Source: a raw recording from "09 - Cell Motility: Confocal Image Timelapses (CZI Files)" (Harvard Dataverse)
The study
Live cells with a constitutive red reporter were imaged hourly in hydrogels (3D culture inferred) to track motility. Conditions are Control, Stiff and CondMed (inferred: untreated, stiffened gel, conditioned medium), each with three gels and three fields per gel, in four sessions. Species, cell type and gel composition are not stated.

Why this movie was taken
It is one routine recording of the set, Control, gel 1, field 1, not chosen for any event. Both panels show the same 639 µm field (10x/0.30, 1.07 µm/pixel). Left, grey: red reporter, maximum projection of 27 planes (nominal step 5.67 µm), so depth is lost. Right: the same signal in red over brightfield (middle plane only), used by the authors to track gel drift. 9 frames, 1 h apart, over 8 h, labelled 37-45 h (file clocks suggest about 2 h later; hour 0 is undefined). Contrast is fixed within the movie; the brightest parts saturate. Drift in xy and focus is uncorrected: motion shared by the whole field is gel or stage drift, and cells may brighten or fade by changing depth. Brightfield also shows objects outside the imaged depth; large round outlines are unidentified.

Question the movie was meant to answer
Do cells in a control hydrogel move or change shape over these hours, beyond any drift of the gel?

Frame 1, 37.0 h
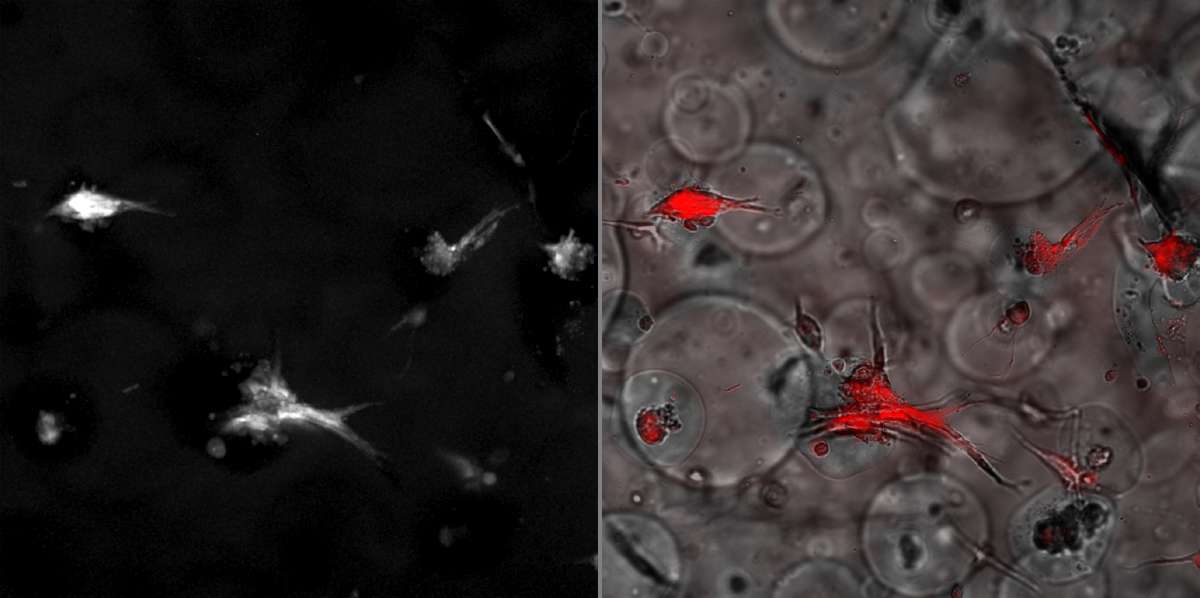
Single cells and small groups here sit inside a hydrogel. To move through it they must extend protrusions, grip the matrix, contract their actin-myosin cytoskeleton, and squeeze through existing gaps or open a path, often with proteases. Those mechanisms are known from other 3D cultures; the constitutive reporter shows cell shape and position, not adhesion, force or proteolysis. The hourly series asks whether untreated cells travel or reshape beyond any motion the whole gel shares.

At 37 h several cells are already well spread, so they have probably found adhesion and room to extend. The brightest is a spindle about 130 µm long, with a tapering process at each end and short knobby protrusions along its flanks. The largest structure sends out several arms, its long ones streaked lengthwise, and could be one cell or several in contact. Other cells are compact and knobby, and one lies beside a dark granular clump within a round outline; it may be poorly attached or dying, but one frame cannot tell. Background haze is weaker around some cells, perhaps because they occupy fluid pockets or locally altered gel. Elongated shapes suggest polarity, but direction and speed need later frames.

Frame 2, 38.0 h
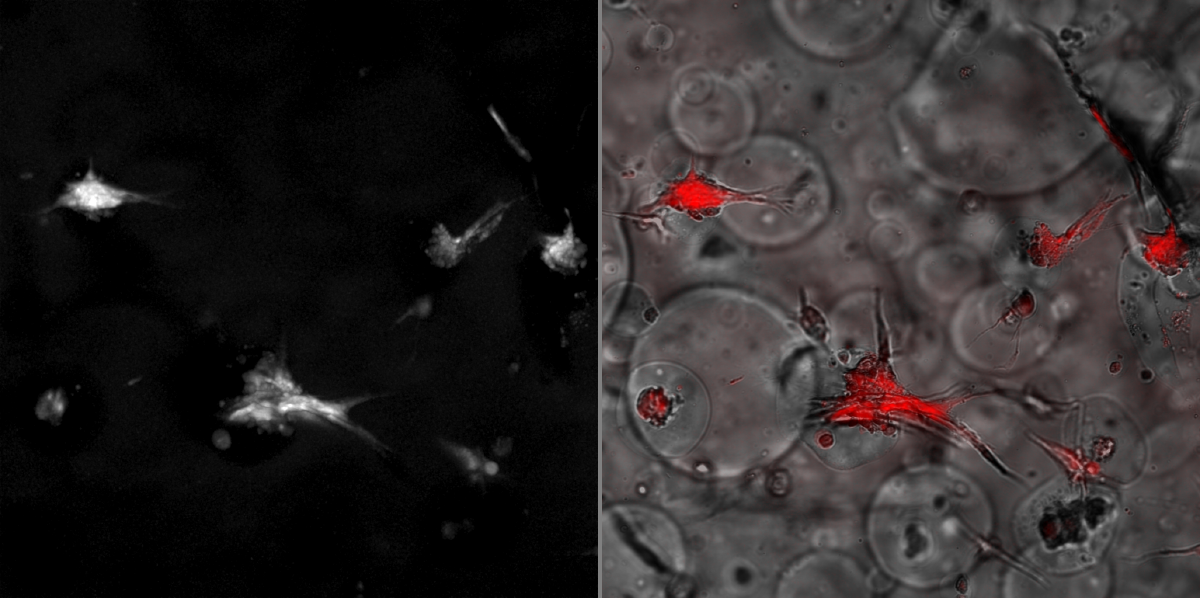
Most of this hour's displacement is the gel drifting, since round outlines, small debris and cells shift together by about 10 µm. The large multi-armed structure largely keeps its place and shape relative to its surroundings, so its arms are probably well anchored.

Against that shared motion, the bright spindle cell is actively reshaping at both ends. It lengthens a thin process away from its long tapered end by roughly 10-15 µm, raises a new spike from its flank, and extends one fork of the long end by about 20 µm, while its body shifts only a few micrometres. This is probably actin-driven probing of the matrix in several directions, without committed travel yet. Its body is also dimmer, from spreading or a change in depth.

The compact cell in the round outline moves about 15 µm relative to it, while a speck beside it does not, and the cell changes outline. That suggests a loosely held cell crawling or rolling in a pocket. The knobby cell at the field's edge moves about 11 µm inward and lengthens an existing spike by about 13 µm, so it too is probing; one interval cannot show whether either motion persists.

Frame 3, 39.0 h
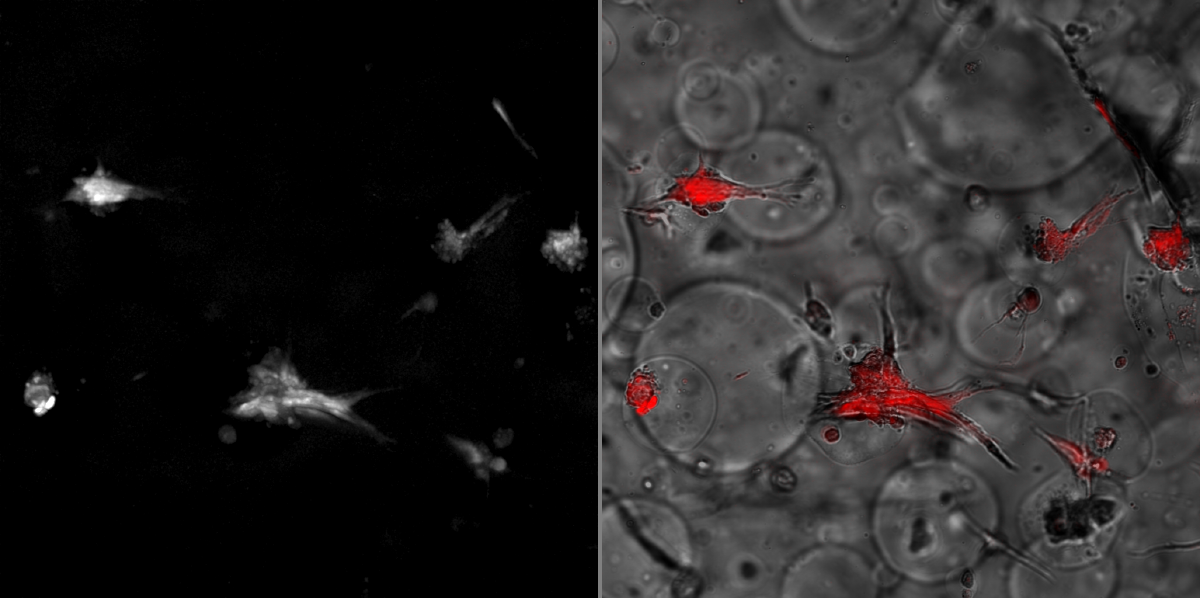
The compact cell is now the most mobile in the field: after subtracting roughly 8 µm of shared gel drift, it has shifted another 15-20 µm, to the edge of its round outline. The speck beside it follows only the gel, which supports a cell crawling or rolling in a loosely confining pocket. It remains rounded, with small knobs and no long leading process.

At one end it now carries two saturated lobes, although the haze and several other cells look dimmer. A field-wide brightness change therefore cannot explain them. The cell may have rolled a dense region into view, concentrated reporter in blebs, or started to condense and die; touching bright debris is also possible.

The spindle cell's new flank spike persists. Reporter in its thin process recedes by about 20 µm, yet a strand still spans that distance in brightfield, so the process has probably thinned and emptied before letting go. The multi-armed structure keeps its body in place, but the fine tip of its thick arm no longer reaches as far, by about 15 µm. The knobby edge cell has lost one of its two spikes and shifts only a few micrometres relative to the gel, so its earlier inward motion has slowed.

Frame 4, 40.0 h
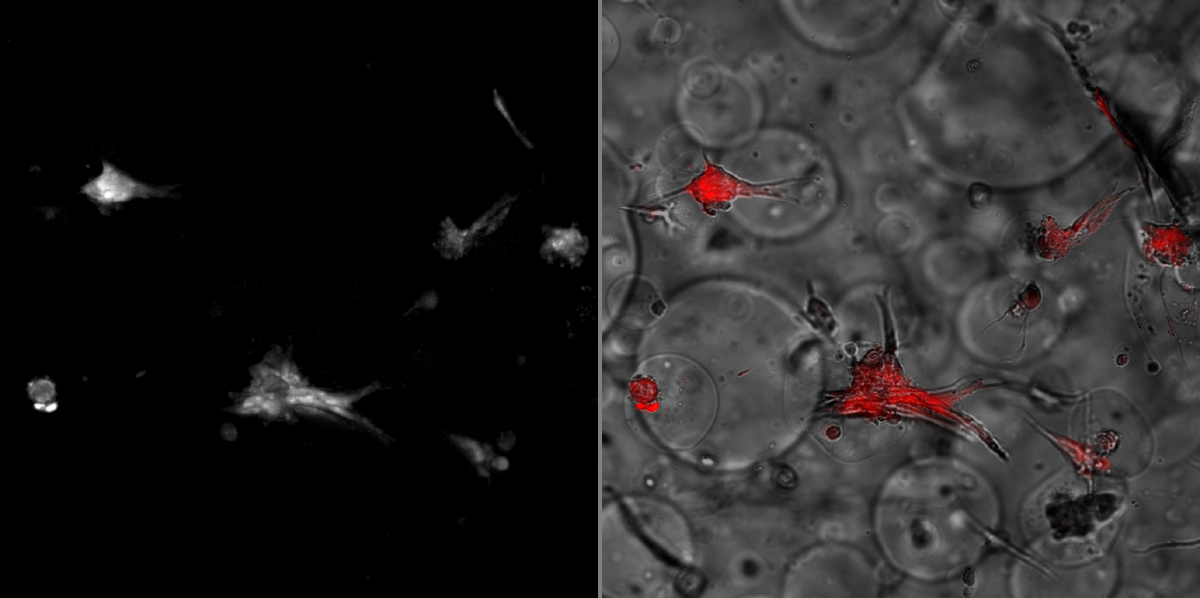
The spindle cell is now pulling in one end and shifting its mass toward the other. Shared gel drift is only about 3 µm this hour, yet the reporter-filled tip at the end that had grown the thin process has drawn in by roughly 20 µm, leaving a blunt edge, and the body has moved about 10 µm the opposite way. Actomyosin contraction, with that end losing its grip, is the probable cause. Reporter in the long tapered process ahead hardly advances, so this is a body shift rather than sustained migration. A fine strand persists behind the cell in brightfield, perhaps a retraction fibre. The flank spike remains on a broader base.

The compact cell has nearly stopped, so its fast movement was not sustained. It is rounder and smoother, and its saturated lobes persist as a pair, turned around its edge and more clearly demarcated. This fits rotation with attached debris or blebs, possibly a dying cell, but does not establish death.

The multi-armed structure holds its body still while remodelling its arms: the thick arm's tip shortens by about another 15 µm, and the thin arm broadens and turns toward a new direction as reporter fades from its old straight tip. The edge cell stays put but has lost its last long spike.

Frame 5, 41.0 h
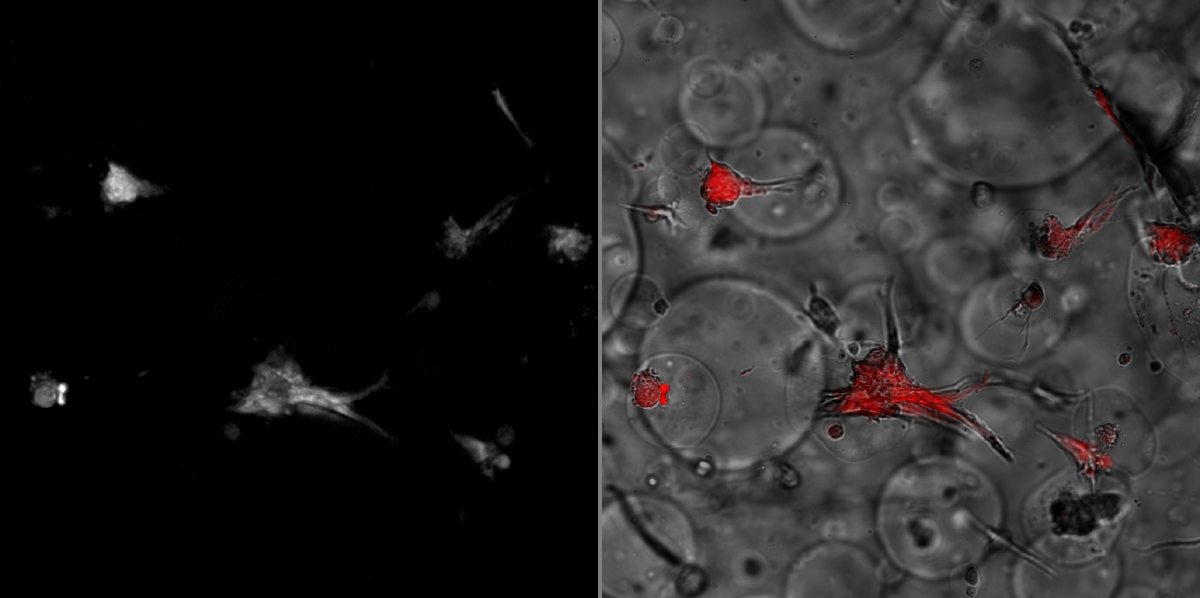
The spindle cell is now contracting from both ends, shortening from roughly 110 to 70 µm while the gel drifts only about 3 µm. Its blunt rear draws in by another 15-20 µm and the reporter in its long process recedes by a similar or smaller distance. The strand behind it is no longer evident, so the rear has probably let go or slid free. In other cells, partial loss of adhesion triggers actomyosin-dependent rounding that leaves retraction fibres behind (PMC10165398). The body shifts about 6 µm the same way as last hour, while the flank spike hardly moves, perhaps marking a remaining grip. Two fine strands still extend ahead in brightfield, so the process may be emptying or thinning below detection rather than fully retracting. This looks more like contraction, with a modest body shift, than front-led migration.

The compact cell's paired lobes have swung about 80° around its edge, keeping their spacing, and small knobs now stand out on another side. That favours rotation as a unit. Ordinary blebs usually last only minutes, so attached dense material or a dying fragment is likelier.

The multi-armed structure's body holds its place, but its thin arm sends a new branch about 14 µm off its old line, so it is exploring while anchored.

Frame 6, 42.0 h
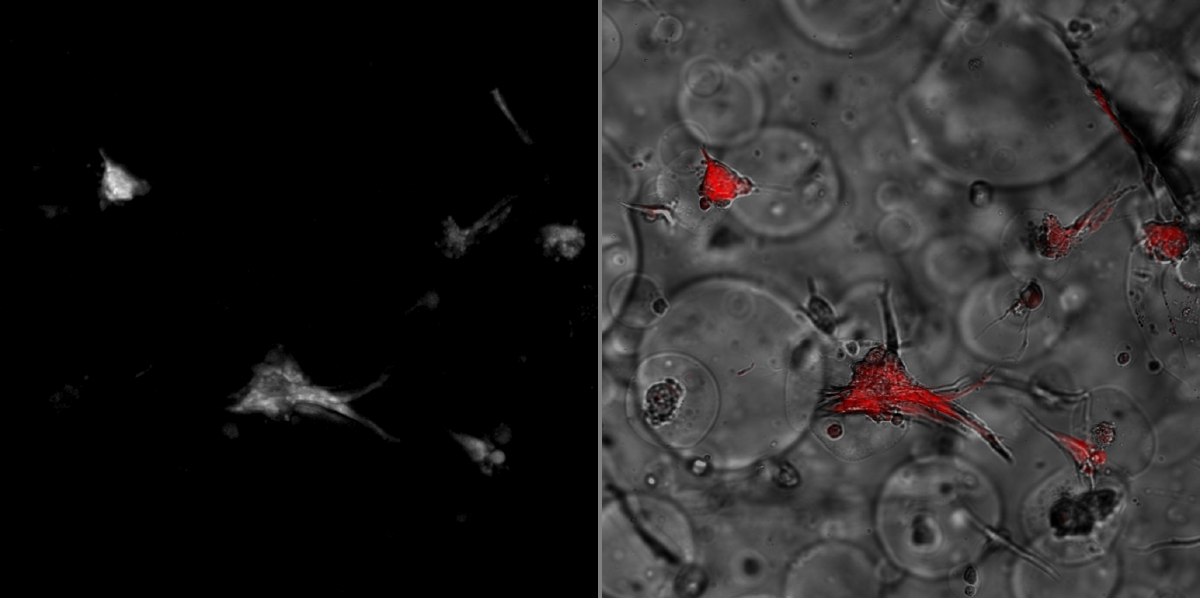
The compact cell has lost nearly all its reporter within the hour. Its signal collapses to a faint speckled trace, yet a dark, granular body remains in brightfield inside the round outline, about 15-20 µm from the cell's last position. Neighbouring cells keep their brightness and local drift is negligible, so bleaching or a field-wide imaging change cannot explain the loss, and simple movement in depth fits poorly. Death with membrane rupture and leakage of soluble reporter is the likeliest reading; dying cells do lose preloaded fluorescent tracer as their membranes become permeable (PMC8720079). No viability marker reports it here, and the granular body may include the clump that lay beside the cell at 37 h. The saturated lobes vanish too, favouring reporter-rich parts of a dying cell over inert debris, unless they detached. Its earlier rolling therefore should not be read simply as migration.

The spindle cell stops shifting its body but keeps remodelling. Reporter in its former long process recedes by another 10-15 µm, and the two strands ahead are reduced to one faint thread, while the flank spike lengthens by roughly 10 µm and sharpens. It may be trading one protrusion axis for another. The multi-armed structure's body stays put as its thin arm's new branch creeps onward.

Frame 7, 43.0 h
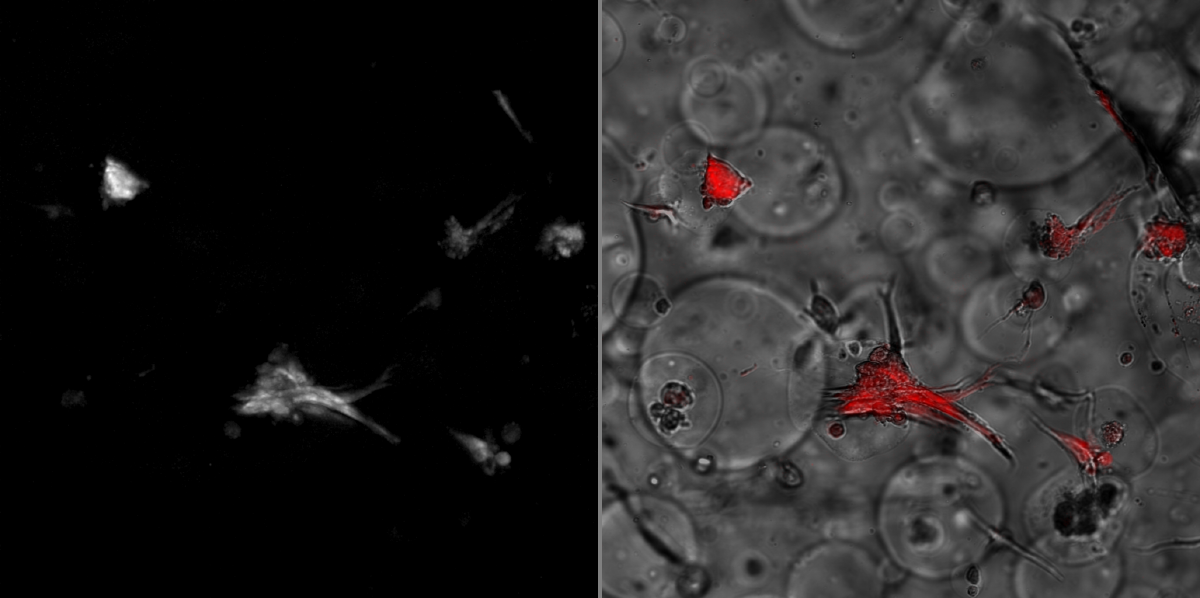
The former spindle cell has lost its new protrusion axis and settled into a compact, three-cornered shape. After allowing for roughly 3 µm of shared gel drift, its flank spike draws in by about 10 µm and its base merges with the body, while the opposite lobe narrows and the last brightfield thread ahead of it disappears. The old long process is therefore no longer detectable in either channel, rather than merely emptied of reporter. The spike that lengthened last hour was a transient probe, which weakens my idea that the cell was trading one axis for another. Actomyosin contraction after weak adhesion is a likely cause. The cell stays bright and its body does not clearly travel, so there is no evidence here that it is dying.

The compact cell regains only a trace of its signal, which still favours death over a passing change in depth. The granular body now appears as two adjoining masses, one holding the faint residual reporter. A cell and an adjacent granular clump were already visible at 37 h, so these may be the same two parts turned apart, and fragmentation need not have occurred.

The multi-armed structure's body moves with the gel, and its thin arm keeps the newer, angled branch.

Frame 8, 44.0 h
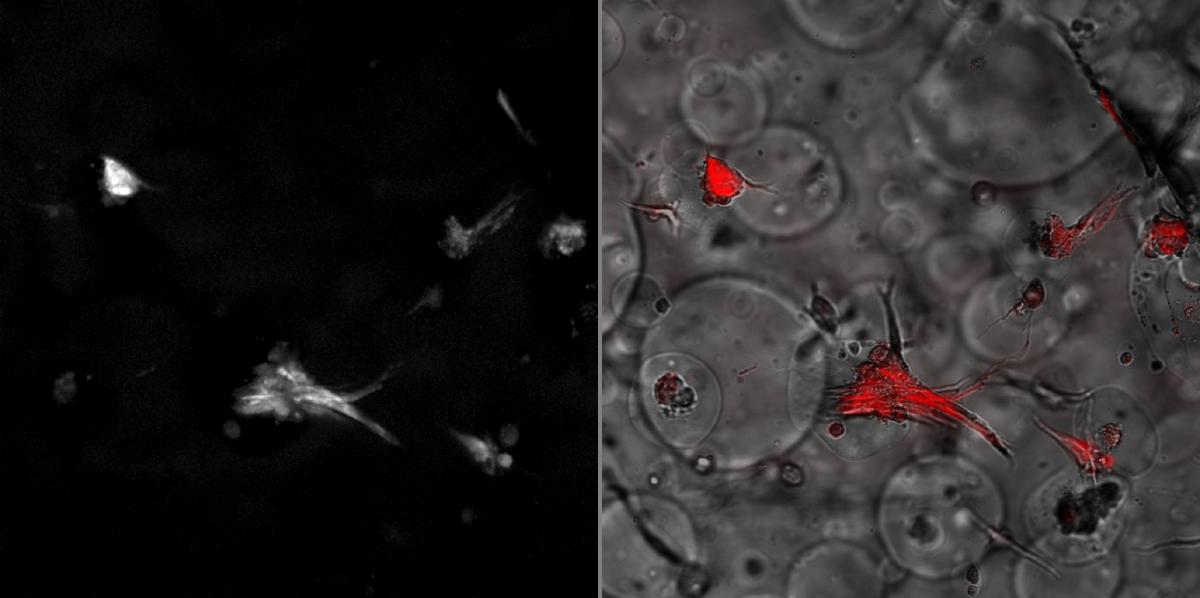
The former spindle cell has begun probing again while its body stays compact. With almost no gel drift this hour, it pushes a thin, forked process from one corner, reaching about 25 µm beyond the previous tip in brightfield, with reporter filling roughly the first 15 µm, and overlapping the neighbouring round outline. No thread was visible there an hour ago, so this is probably new actin-driven growth. The body keeps its size and shape; it brightens and partly saturates, but other cells and the haze brighten too, so this is no evidence of contraction. Because its body barely travels, this is still remodelling without committed migration.

The granular pair inside the other round outline has swung from roughly stacked to side by side, moving its reporter-bearing part about 15 µm while the nearby speck stays fixed. Passive tumbling of a corpse fits best. Its residual reporter rises about threefold, more than the field-wide brightening, so some reporter had been hidden or stayed trapped in a compact mass; death remains likely but is not shown.

The multi-armed structure keeps its body in place while its angled thin arm reaches a little farther and forks.

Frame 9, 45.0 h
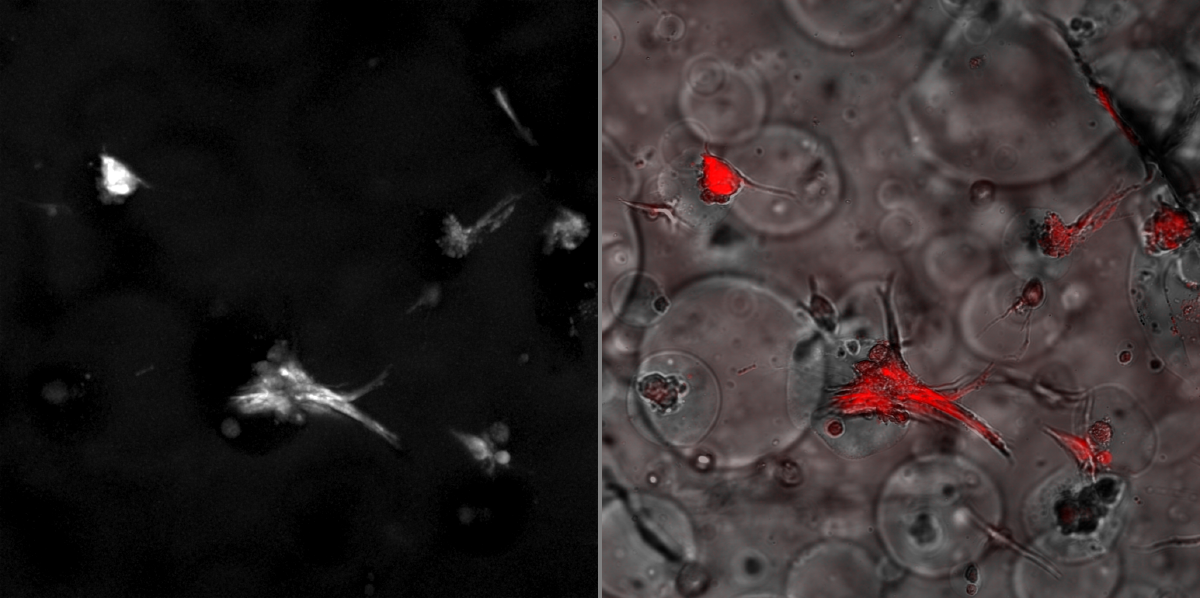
The former spindle cell is still probing from a stationary, compact body. With only a few micrometres of gel drift, its corner process reaches roughly another 20-25 µm in brightfield, while the reporter in it recedes by about 10 µm. The process is therefore probably extending as a very thin strand holding little cytoplasm. A short spike also regrows by about 8 µm at the corner where the earlier flank spike had been drawn in, so that site is used again. The cell has shortened and changed axis since 37 h without settling into directed migration.

The granular remains merge into one ragged mass, whose reporter-bearing part shifts about 10 µm and dims against stronger haze. Continued tumbling and breakdown fit a corpse, though death remains an inference.

The multi-armed structure keeps its body in place, but its angled thin arm draws back by about 10 µm in both reporter and brightfield, so this is a retraction rather than fading. The knobby edge cell shifts about 6 µm and raises a new blunt edge, so it remains active. Haze stays low around several cells, consistent with fluid or altered gel, though not proof of proteolysis. Overall, these control cells show more reshaping than sustained travel.

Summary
Cells in this gel kept their bodies nearly in place by anchored protrusions and probably actomyosin tension, while repeatedly remodelling those protrusions as the gel drifted. Drift was largest from 37 to 39 h, then small. A spindle cell about 130 µm long extended processes at both ends and a flank spike at 38 h, then drew in one end at 40 h and both by 41 h. Its centre had moved almost 20 µm net of drift by 41 h, mostly as its rear shortened, then drifted partly back, leaving about 15 µm overall. By 43 h it was compact and three-cornered, its old long process gone; at 44-45 h it extended a thin process again without travelling. The multi-armed structure kept its body in place, but the tip of its thick arm drew back by about 30 µm from 38 to 40 h, and its thin arm grew a branch in a new direction from 40 to 44 h, then shortened. A knobby edge cell lost its spikes by 40 h and later raised a new edge.

A compact, rounded body shifted and rotated in its round pocket at 38-41 h, and its bright signal was gone by 42 h, leaving granular material that kept tumbling. Death is the likeliest reading, but no marker reports it, and a granular clump already lay beside the cell at 37 h, so the material may not be wholly that cell's remains.

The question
Partly answered. Several cells change shape beyond drift: the spindle shortens and rounds while the neighbouring outlines keep their form (39, 41, 43 h), then sends out a thin process (45 h); the multi-armed structure redirects an arm and the edge cell loses its spikes. Net shifts are small, about 15 µm for the spindle and 17 µm for the edge cell over 8 h, and neither is sustained migration. In two other control fields most bright cells moved less than about 6 µm net of drift. The compact body's displacement looks passive and should not count as motility. Hourly sampling misses fast protrusions, the projection hides travel in depth, and three fields are still few. Comparing 37 with 45 h without drift correction would overstate movement.

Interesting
1. The spindle's strand lengthens in brightfield at 45 h while reporter in it recedes. It may be a probe too thin to hold much cytoplasm. Re-use of an old retraction fibre is possible but less likely, because none was visible at 43 h. Moderately sure. Test with membrane and actin labels every few minutes, with and without myosin inhibition.

2. The pocket's contents tumble freely, suggesting fluid or very soft gel inside. The bright body and granular clump could be one dying cell, or a cell and older debris that stay together; two masses are visible at 37 and 43 h. Fairly sure of the loose confinement, unsure of identity. Test with brightfield stacks, a viability dye, a caspase reporter and tracer beads.

3. Haze is lower around several cell-bearing pockets at both 37 and 45 h, while some large round outlines without an obvious cell are as hazy as the gel. Cells may have altered nearby gel, or settled in pre-existing cavities; shadowing is possible. The haze as a whole falls and returns over the 8 h in three control fields alike, so that change is probably from imaging conditions rather than these cells. Low confidence in cause. Test with labelled gel, cell-free controls, imaging from seeding and protease inhibition.

